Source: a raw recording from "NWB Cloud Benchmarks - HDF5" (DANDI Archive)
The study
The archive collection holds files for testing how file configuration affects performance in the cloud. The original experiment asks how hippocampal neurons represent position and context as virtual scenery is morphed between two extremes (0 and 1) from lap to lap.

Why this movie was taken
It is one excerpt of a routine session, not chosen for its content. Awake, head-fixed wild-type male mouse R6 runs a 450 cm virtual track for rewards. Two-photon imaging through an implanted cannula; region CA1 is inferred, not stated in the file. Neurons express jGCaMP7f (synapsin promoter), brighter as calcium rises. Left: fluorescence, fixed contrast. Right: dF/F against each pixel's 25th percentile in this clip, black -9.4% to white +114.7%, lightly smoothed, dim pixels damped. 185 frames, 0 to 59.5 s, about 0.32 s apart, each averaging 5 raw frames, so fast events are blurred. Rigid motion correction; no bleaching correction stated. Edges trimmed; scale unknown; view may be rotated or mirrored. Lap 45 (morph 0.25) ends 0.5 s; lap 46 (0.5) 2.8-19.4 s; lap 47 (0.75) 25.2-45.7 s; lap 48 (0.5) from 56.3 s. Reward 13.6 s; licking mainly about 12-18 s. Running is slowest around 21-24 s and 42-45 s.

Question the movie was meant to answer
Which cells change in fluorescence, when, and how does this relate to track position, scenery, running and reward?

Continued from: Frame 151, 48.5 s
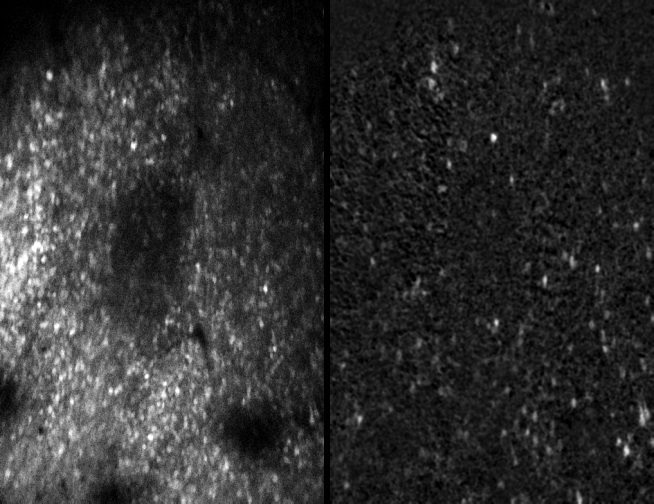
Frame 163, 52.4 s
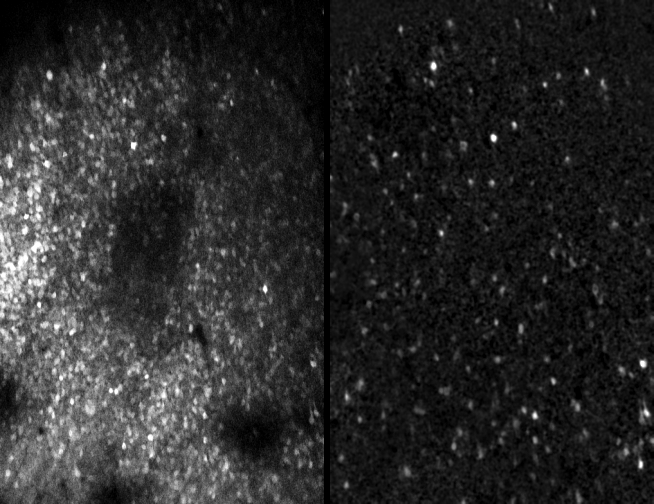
The active set keeps turning over during the gap after lap 47, so handover does not require a lap in progress. Near the lower dim patch, a soma builds from about 48.8 s and is strong by 50.4 s. Another at the side margin, above the persistent processes, climbs from 48.8 s and is brightest from 51.4 s. An upper-layer neighbour of the already bright soma is clear by 50.4 s, and several weaker upper-layer cells appear by 51.7-52.4 s. The mouse is running, but its virtual position reads -50 cm at both 48 and 51 s, so progress along the track cannot be what moves activity from cell to cell. Lap 48 starts only at 56.3 s, so its scenery does not explain these rises either. Distance run on the treadmill, time since the lap ended or internal dynamics could; in other work, CA1 pyramidal cells can encode elapsed time or distance [PMC12712063].

Meanwhile, a thin process across the large dim patch is lost by 51.1 s and several late-lap cells stay weak or fade further. Streaking clears by 49.2 s without restoring them, so their run-down was probably real, with less spiking and calcium clearance, although sharper focus may reveal some small somata.

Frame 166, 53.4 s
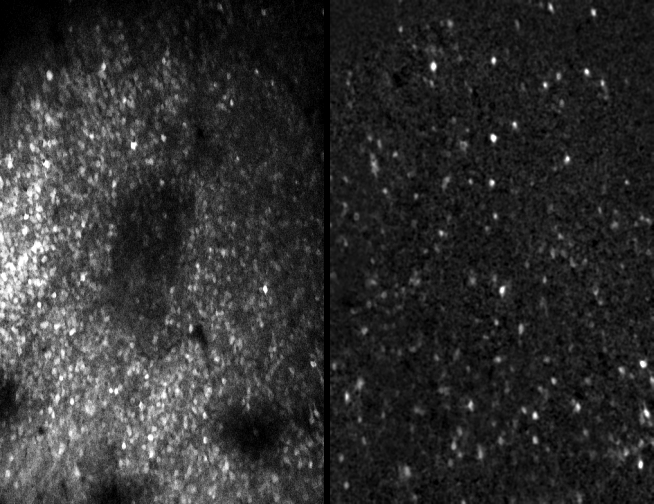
Several neurons join within about a second, still some 3 s before lap 48, so activity keeps turning over during the gap without the next lap's scenery. At the lower edge of the large dim patch, a soma that is faint at 52.4 s climbs through 53.0 s and is bright at 53.4 s. Across the patch, another strengthens by 52.7 s and is strong by 53.0 s, and one near the top of the layer is clear only from 53.0 s. Their rises span successive frames, which suggests repeated spiking rather than single spikes. A soma at the patch's upper edge and a weaker one within it also gain signal.

Meanwhile, one upper-layer soma fades and a few weaker cells dim, while the brightest carried-over cells hold. The small dark gap keeps its outline, making a focus shift an unlikely cause. The onsets are close but not simultaneous. Virtual position reads -50 cm at both 51 and 54 s, so neighbouring fields along the track are an unlikely cause; a shared input or a sequence tied to running or elapsed time is more plausible.

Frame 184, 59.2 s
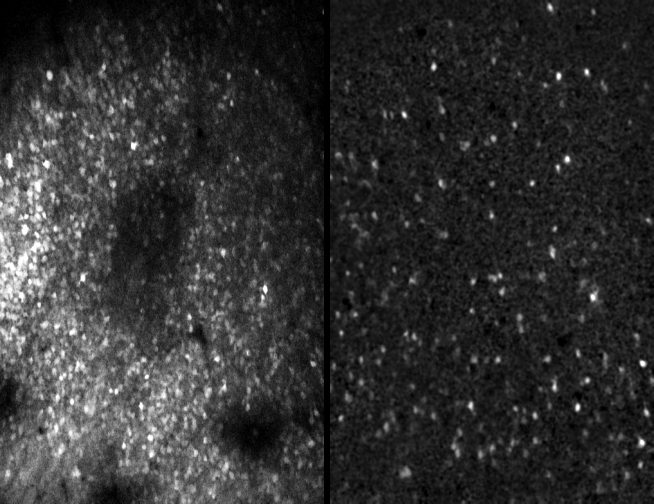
The active set carries over into lap 48 (morph 0.5) with partial handover, so a third lap start passes without a reset. Recruitment peaks in the gap, with some 25 sites rising between 54 and 55 s while the mouse is still running, so such bursts need neither reward nor a pause. The soma at the lower edge of the large dim patch stays bright through 55.3 s, then fades steadily to about half by 59.2 s, as expected when bursting eases and calcium is cleared. Beside the lower dim patch, a soma builds by 54.3 s and stays bright to the end, probably through continued spiking, while a neighbour above it peaks around 55.3-56.3 s and declines. These rise before the lap start at 56.3 s, so the new scenery cannot have started them.

Cells from early lap 46, which had the same morph 0.5 scenery, then return. One of the somata near the top that rose at 4.5-5 s is strong again at 59.2 s, the lower soma that rose at 4.2 s is up by 58.2 s, and a cell in the compact group relights by 58.2 s, beside a faint ring around an already bright cell. Ten of the 27 sites rising in these first 3 s also rose at the start of lap 46 (chance: one or two), nine of them within about half a second of the same time after lap start. Only two also rose at the start of lap 47 (morph 0.75), near chance. This is what place cells that distinguish the sceneries would do, though one repeat is not proof.

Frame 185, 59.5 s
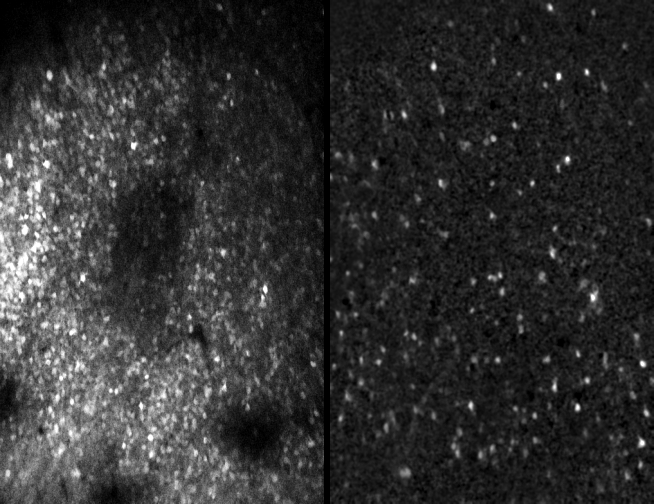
The active population is essentially held over this last third of a second, about 3.2 s into lap 48 (morph 0.5). Bright upper-layer somata, the bright cell across the large dim patch and the soma beside the lower dim patch keep most of their calcium. Over so short an interval, slow calcium clearance alone could hold the signal up, so this does not prove continued spiking. No new soma rises convincingly above the flicker.

Many weaker cells and the background dim slightly together, while the small dark gap lengthens and branches. Tissue motion or a focus shift explains this better than many neurons falling silent at once.

Across the clip, small, changing groups of neurons hand over with overlap through laps, gaps and reward, without a layer-wide reset. The return of early lap 46 cells at matching moments of lap 48, but hardly of lap 47, points to fields set by position and scenery together, although a single repeat cannot establish it and speed, reward and time are still not separated.

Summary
The neurons, probably in the CA1 pyramidal layer, carry a sparse, shifting code: a cell brightens when bursts admit calcium that jGCaMP7f binds, then fades as bursting eases and calcium is cleared. At 0 s a scattered minority is active and partly winds down by 3.6 s. Through lap 46, different somata are recruited in turn (4.2-12.6 s). About 33 of 658 sites then rise at 14-15 s, just after reward at 13.6 s, and activity runs down by 21.3 s. Another clustered set joins during the slow stretch in the gap (21.7-23 s), and two of its cells carry over into lap 47. Handover resumes (27.8-40.4 s), a different group joins as the mouse nearly stops near 430 cm (41-43.7 s), and it outlasts the lap end at 45.7 s. Turnover continues in the gap (46-55 s), and early in lap 48 cells from early lap 46 return. Place fields shaped by entorhinal and CA3 input and local inhibition would produce much of this, but turnover in the gap, where virtual position reads -50 cm, needs another source, such as distance run or elapsed time.

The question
Partly. Sparse, changing subsets of cells are active: compare 0, 17.5, 27.2, 43.7 and 59.5 s. Position and scenery: of 27 sites rising in the first 3 s of lap 48 (morph 0.5), 10 also rose at the start of lap 46 (morph 0.5; chance 1.4), nearly all within half a second of the same time after lap start, but only 2 at the start of lap 47 (morph 0.75; chance 1.1). Over whole laps, 46 and 47 share no more cells than chance. This fits place cells that distinguish the sceneries; in other CA1 work, changed scenery remaps cells globally or in rate, depending on the size of the change [PMC10120768]. It rests on one repeat of 3 s. Reward: recruitment runs at about three times the previous rate within 1.5 s of delivery, though still about 5% of sites, and the same stretch passed unrewarded on lap 47 (36-37 s) recruits about a third as many. One delivery, with slower running and different scenery, cannot establish reward coding. Running: groups appear near both slow stretches (22.6, 42.7 s) but share almost no cells, so slowing alone does not choose them.

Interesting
First, cells from early lap 46 return early in lap 48 but hardly in lap 47 (4-5 and 57-59 s). They could be fields specific to morph 0.5, or fields present on all laps that happened to fail on lap 47. Resting tissue texture does not recur, so focus is an unlikely cause. Confidence is high that the overlap is real, moderate on scenery; many laps of each morph value from the same session would test it.

Second, many neurons switch on close together at 14.5-15, 21.7-23, 42.0-42.5 and 54-55 s. Reward and slowing accompany the first three, but the last comes during running. Ripple-related recruitment, reward or end-of-track inputs could contribute. Confidence is moderate that the bursts are real and low on cause. Faster imaging with hippocampal field recordings and many pauses would test it.

Third, about a third of the sites recruited in the first gap, including two upper-layer somata and a thin process toward the side margin (around 2 s), rise again after lap 47 (46-49 s). They may code the return to the start, but other processes in that region also light mid-lap (29.8 s) and focus shifts too; confidence is moderate for the somata and low for the processes. Many gaps, with a calcium-insensitive structural marker, would test it.

